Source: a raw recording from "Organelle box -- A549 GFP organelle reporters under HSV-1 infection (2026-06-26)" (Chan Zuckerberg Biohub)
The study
Live A549 human lung adenocarcinoma cells, each well carrying one GFP-tagged organelle marker, are left uninfected or given mCherry-tagged herpes simplex virus 1 (HSV-1) at MOI 3 and imaged on a spinning-disk confocal.

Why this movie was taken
It is one of 32 infected fields (wells B4, C4) with GFP-tagged ACTB, a marker for the actin cytoskeleton; 9 uninfected fields (well A4) are the control. It was not chosen for what it shows. Four panels show one field: top left, GFP-ACTB (maximum projection, which may not span the cells' whole depth); top right, label-free phase reconstructed from brightfield, one plane; bottom left, the virus's mCherry, which fills infected cells, one plane; bottom right, Hoechst (DNA), one plane. Seven frames, at 0, 3, 6, 9, 12, 15 and 18 h after virus was added; 0.352 µm per pixel. Cells can move, divide or detach unseen between frames. Fluorescence is shown at gamma 0.7 with fixed contrast, and the brightest parts can saturate. Bleaching, drift and focus are not corrected. Fields of one well may overlap and are not independent replicates.

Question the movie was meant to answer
Do the actin reporter, cell shape, viral mCherry signal and nuclear DNA stain change over 18 h after virus is added, and if so, how and when?

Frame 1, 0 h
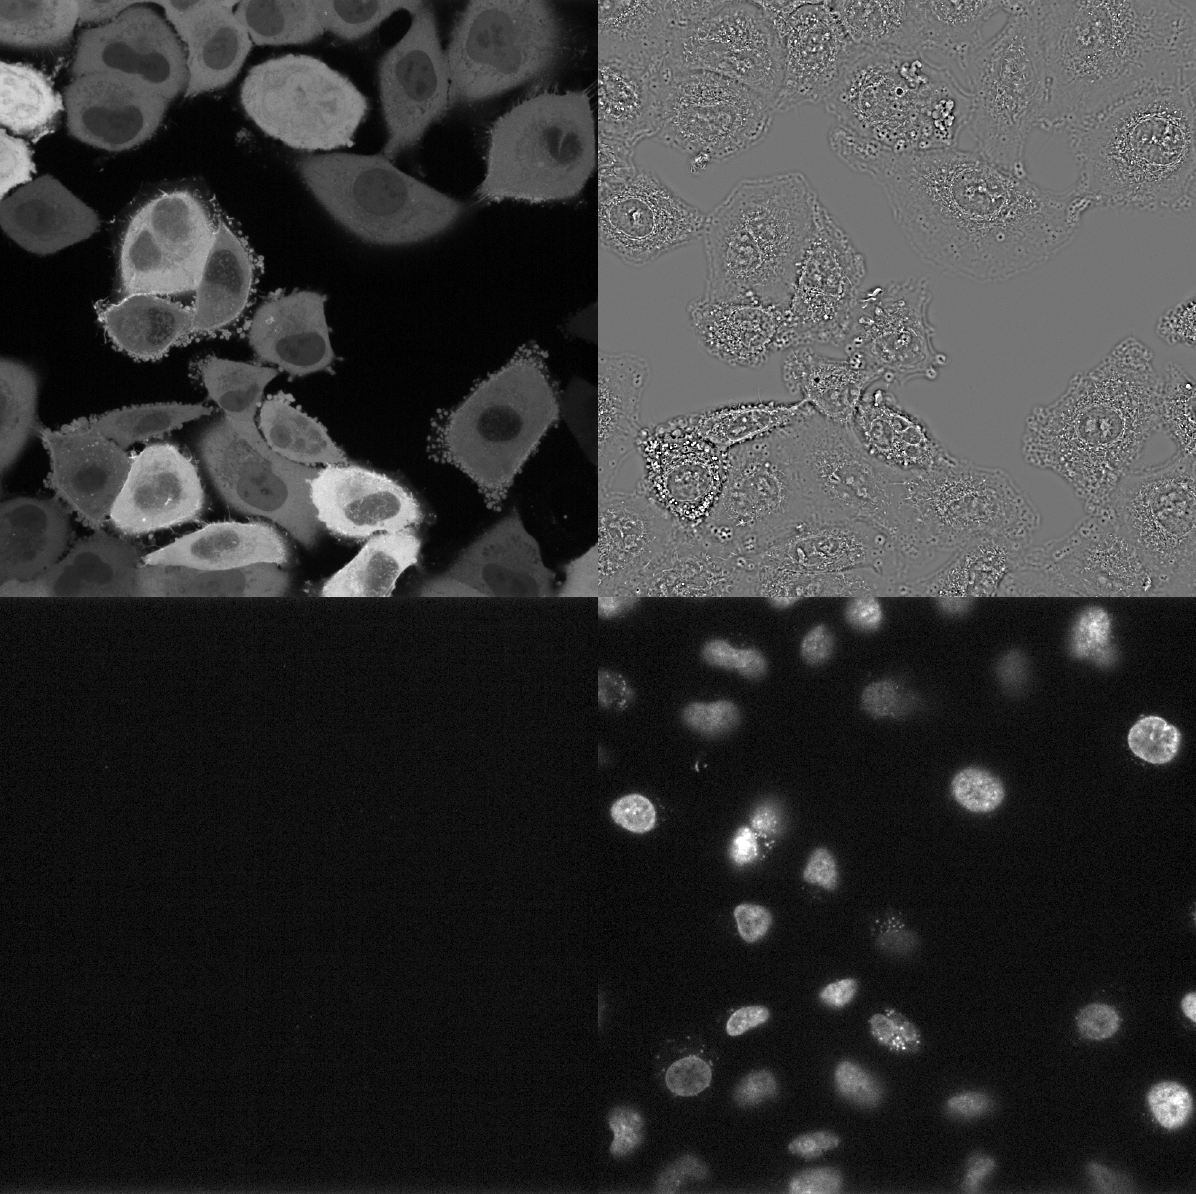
A549 cells are flat epithelial tumour cells whose shape depends on actin: monomers exchange with filaments, which form the cortex under the membrane, the protrusions at free edges and the anchorage to the substrate. HSV-1, from other work, fuses with the cell, sends its capsid along microtubules to a nuclear pore and releases its DNA into the nucleus, where viral transcription and replication displace host chromatin. The experiment asks whether actin, shape and nuclear DNA change as viral mCherry builds up. At MOI 3, about 95% of cells should receive at least one infectious particle if uptake is random.

At this starting point the cells show no viral expression: mCherry is at background. Most are spread in a loose sheet with open gaps. GFP-ACTB is mostly diffuse in the cytoplasm, so much of it is probably unpolymerized, with enrichment at some margins and in fine spikes. Its level varies widely between cells, and nuclei are darker, as expected if actin is largely kept out of them. Several cells already carry bead-like blebs along their edges, too early to blame on viral genes; handling stress is one possibility. Hoechst marks mostly intact, textured nuclei, some lobed; a few cells carry scattered puncta and one nucleus looks unusually bright and compact, so some abnormal cells precede infection.

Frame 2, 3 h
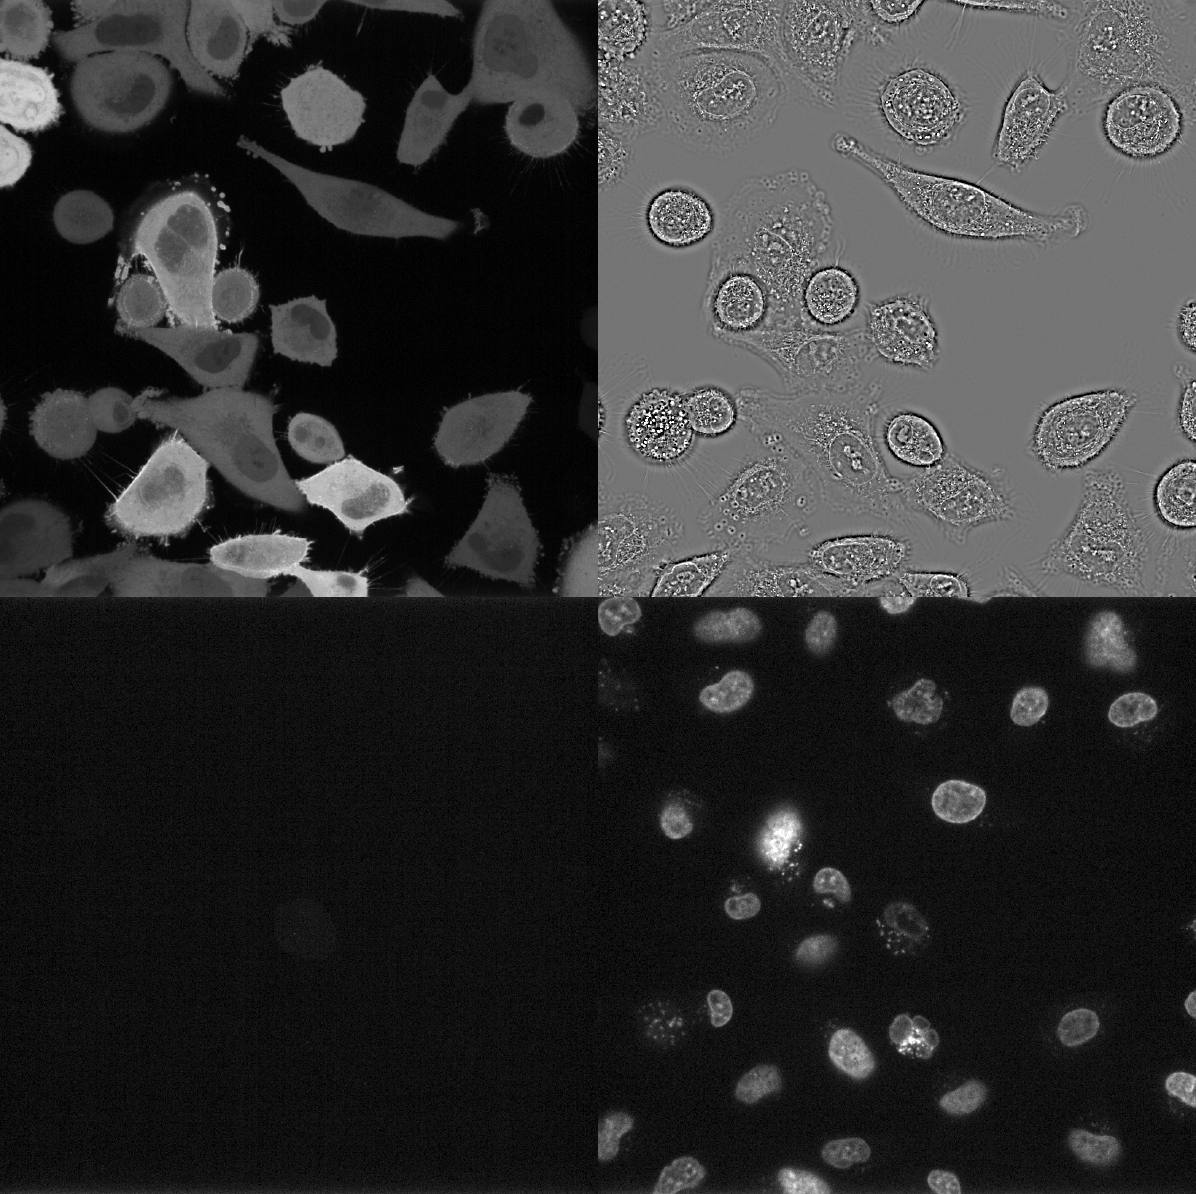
Many cells are losing adhesion and contracting before most show viral expression: the area covered by GFP-ACTB falls from about 60% to 45% of the field. Several spread cells have become near-spherical, while the broad cell in the upper gap has drawn into a spindle. Fine GFP-ACTB-positive strands trail from some margins, probably retraction fibres left where the edge pulled in from its attachments. The bright binucleate cell has gathered its thick cytoplasm inward, although phase still shows a thin sheet around it. Rounded cells keep interphase-like nuclei without visible mitotic chromosomes, which argues against division as the main cause.

Faint mCherry now fills one angular cell beside that cluster, the first sign of viral gene expression here. Its dim, puncta-surrounded nucleus already looked unusual at 0 h, so that is not clearly viral. Three uninfected fields spread further over the same three hours, so the contraction probably follows from virus exposure: incoming virion proteins or early viral products could loosen adhesion before mCherry accumulates and matures. Sharper rims in some nuclei could mean early chromatin displacement, or rounding cells lifting their nuclei into this single plane.

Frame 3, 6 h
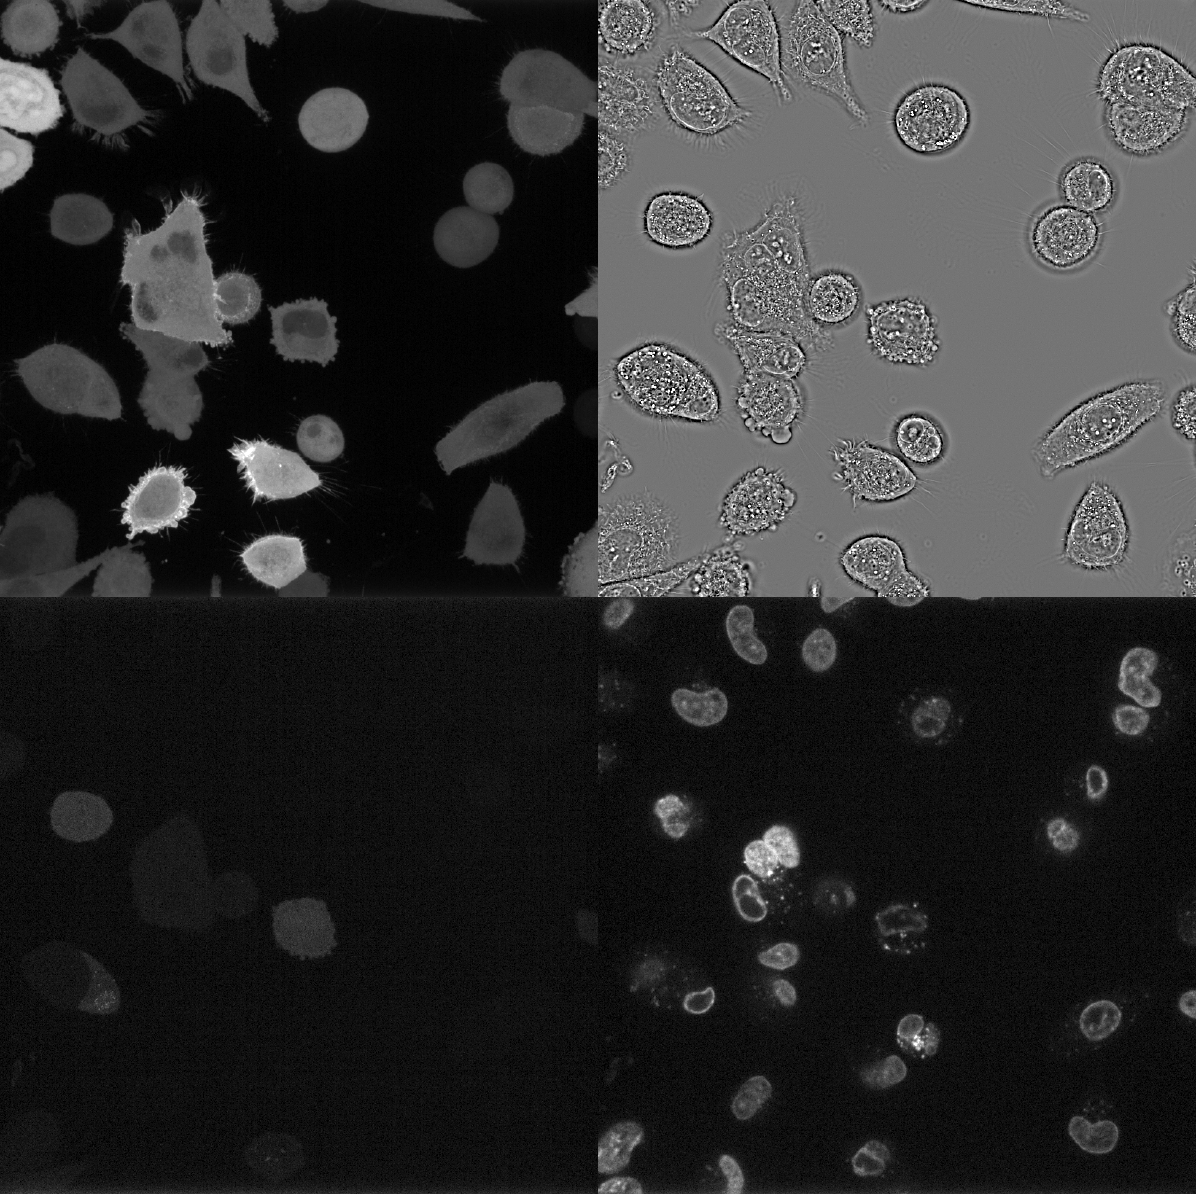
Viral gene expression is spreading through the population, and host chromatin is starting to move aside. mCherry has risen in the angular cell and now fills the isolated round cell, with fainter signal in the binucleate cell and a few others. Several nuclei show a Hoechst rim around a dim interior, including that of the brighter mCherry cell in the left-hand pair. This fits expanding viral replication compartments pushing chromatin outward, though this stain cannot identify viral DNA.

The binucleate cell's thick cytoplasm is broad again, by re-spreading or by merging with a neighbour. One rounded neighbour's outline has gone, and a third, rimmed nucleus lies within the shared GFP-ACTB and mCherry area at that neighbour's former place: probably virus-driven fusion, though overlap is possible. The other rounded neighbour keeps its outline but matches the large cell in faint mCherry. The left-hand pair keeps a sharp mCherry boundary, so those two have probably not fused.

Two strongly GFP-ACTB-positive cells without clear mCherry have shrunk, gaining actin-rich blebs or spikes. Contraction therefore does not require visible mCherry. GFP-ACTB now covers only about a third of the field while uninfected fields keep filling in, which favours early infection over handling stress.

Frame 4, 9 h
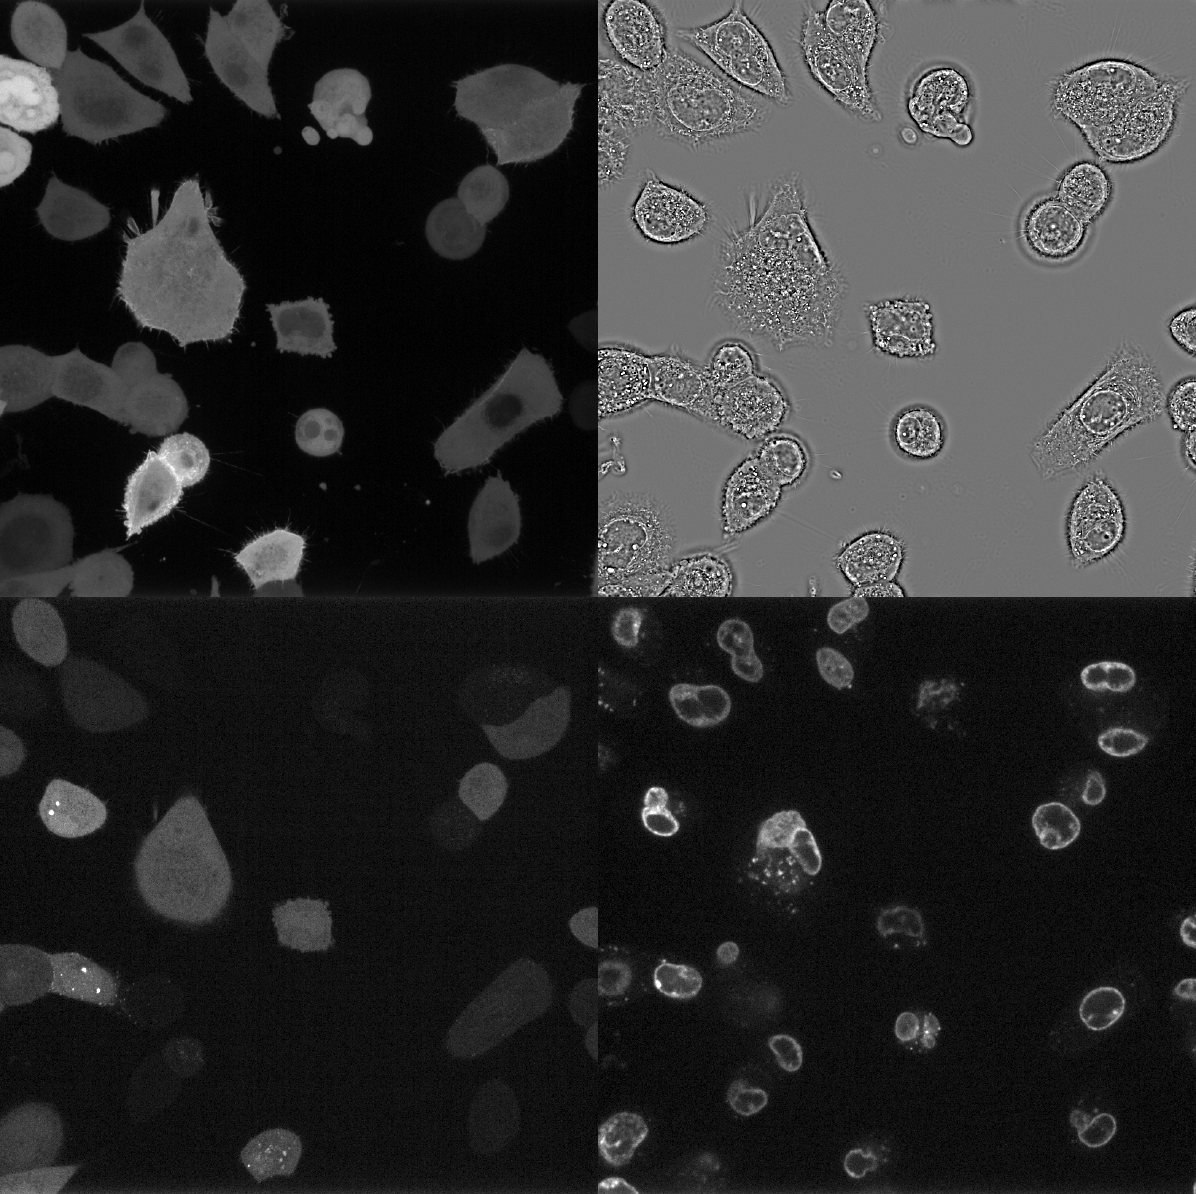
Infection has become widespread: mCherry is now detectable in most cells, and Hoechst forms rims around dim interiors in many more nuclei. The lower cell of the rounded pair now has a larger, sharply rimmed nucleus despite faint mCherry. Replication compartments are probably expanding and displacing chromatin, though focus may affect apparent size. The mCherry aggregates in a few cells could be assembly sites or degradative compartments. Where one bright, punctate cell meets a nearly mCherry-negative neighbour, puncta also lie along the contact, possibly virus passing across.

Rising viral expression does not impose steady rounding. The isolated round cell becomes angular and the upper-right pair flattens as mCherry rises, so the early contraction is at least partly reversible. One strongly GFP-ACTB-positive cell has apparently moved against its neighbour, trailing probable retraction fibres.

Sharp mCherry boundaries still separate several touching cells, so fusion is not general. The large, formerly binucleate-looking cell has now lost its second rounded neighbour too, whose mCherry already matched its own: it has probably fused with it, though it may have covered it. The upper round cell blebs and sheds fragments around broken-up Hoechst signal, suggesting death; its faint mCherry and earlier puncta leave the cause uncertain.

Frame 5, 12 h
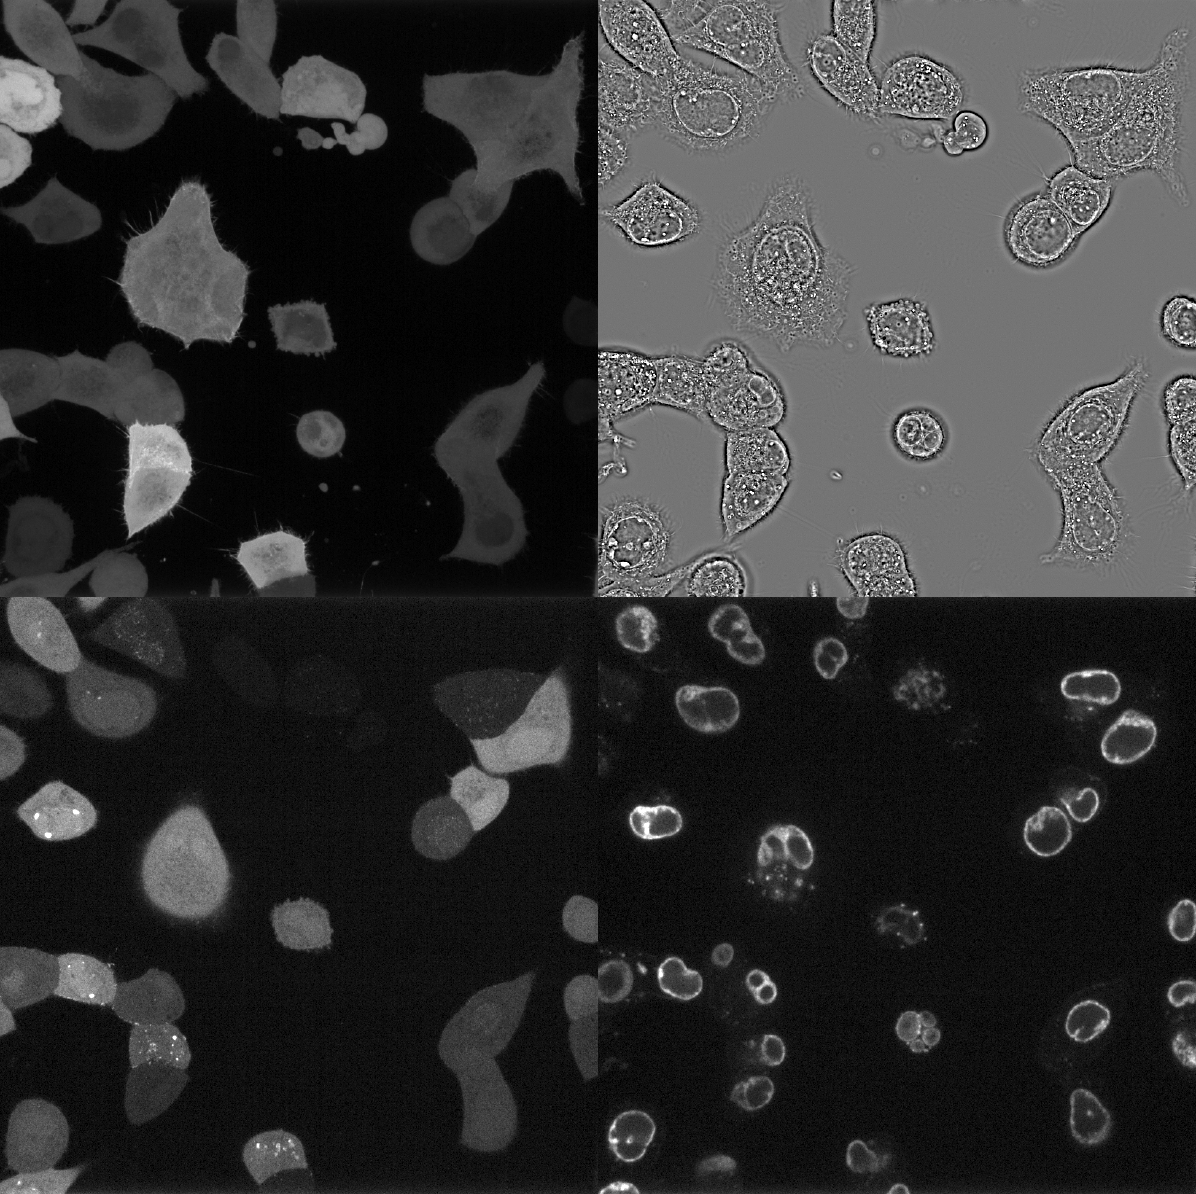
Infection is deepening while many cells regain adhesion. mCherry climbs in most cells, and more of them now carry puncta, which could be assembly sites or degradative bodies. The cell that had puncta along its contact with a bright neighbour at 9 h, when its interior was near background, now clearly expresses mCherry, by spread or by slow first infection. Hoechst remains at the rim of most nuclei; the brighter upper-right cell's nucleus looks larger, consistent with growing replication compartments, though focus may contribute.

The actin cytoskeleton still responds: the upper-right pair spreads into pointed, concave-edged shapes, and the strongly GFP-ACTB-positive pair loses its blebs and flattens together along an actin-rich contact. The upper cell of that pair does so as its mCherry and puncta brighten, so viral expression and spreading coexist. Sharp mCherry steps at both contacts argue against fusion there. Two right-hand cells that were separate and about twofold apart in mCherry at 9 h now join with no step in mCherry or GFP-ACTB, so they have probably fused and mixed their cytoplasm.

The upper blebbing cell, which I suggested was dying, has broadened and left its fragments beside it; its Hoechst is still scattered, so death is less certain. The isolated round cell with lobed DNA stays mCherry-negative.

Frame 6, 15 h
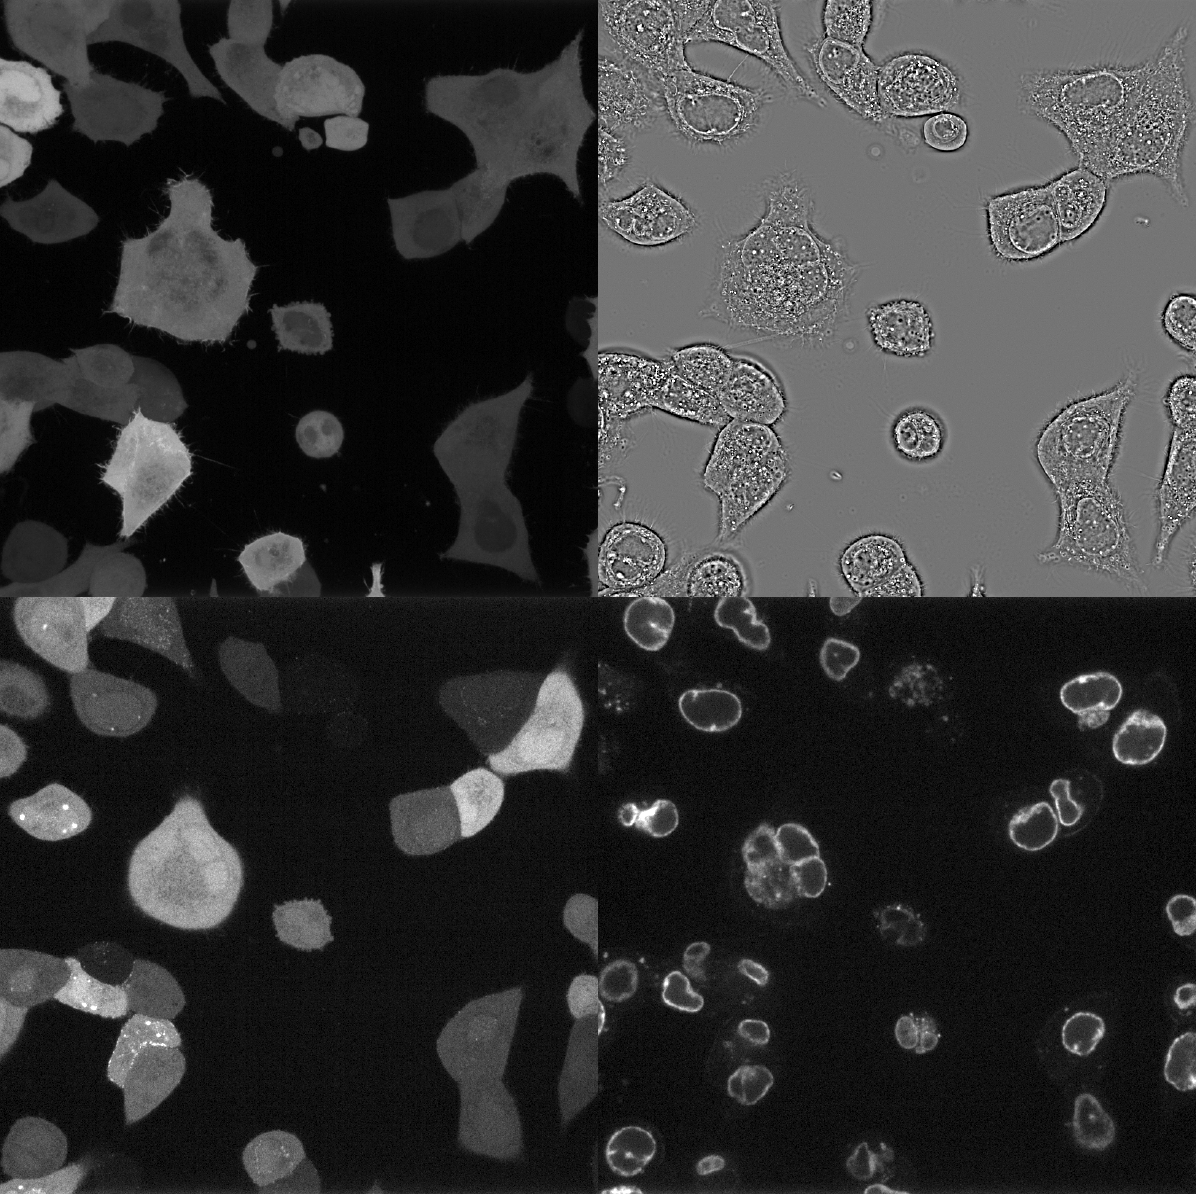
Viral expression keeps building without general cell collapse. mCherry rises again in most cells, and the elongated cell beside the fragmenting one, barely above background at 12 h, now clearly expresses it: a slow first infection or later spread from neighbours. A small round cell wedged among brighter neighbours, at background at 12 h, has also begun to express mCherry, dimly and with puncta; the sharp boundaries around it show that contact has not mixed their cytoplasm. The isolated round cell remains negative.

Actin still supports attachment and shape change: the lower round cell of the rounded pair near the upper right flattens into a squared outline as its mCherry rises. In the strongly GFP-ACTB-positive pair, the upper cell extends alongside its partner and mCherry puncta line up at their contact, possibly reflecting virus transport to the junction.

The large cell's nuclear region now shows about four clustered Hoechst profiles, some brighter in mCherry than the surrounding cytoplasm. Two starting nuclei plus one from each rounded neighbour that vanished by 6 and 9 h would give four, so a fused, multinucleate cell is the likeliest reading, although a lobed nucleus remains possible. Rims persist elsewhere, so chromatin displacement appears sustained.

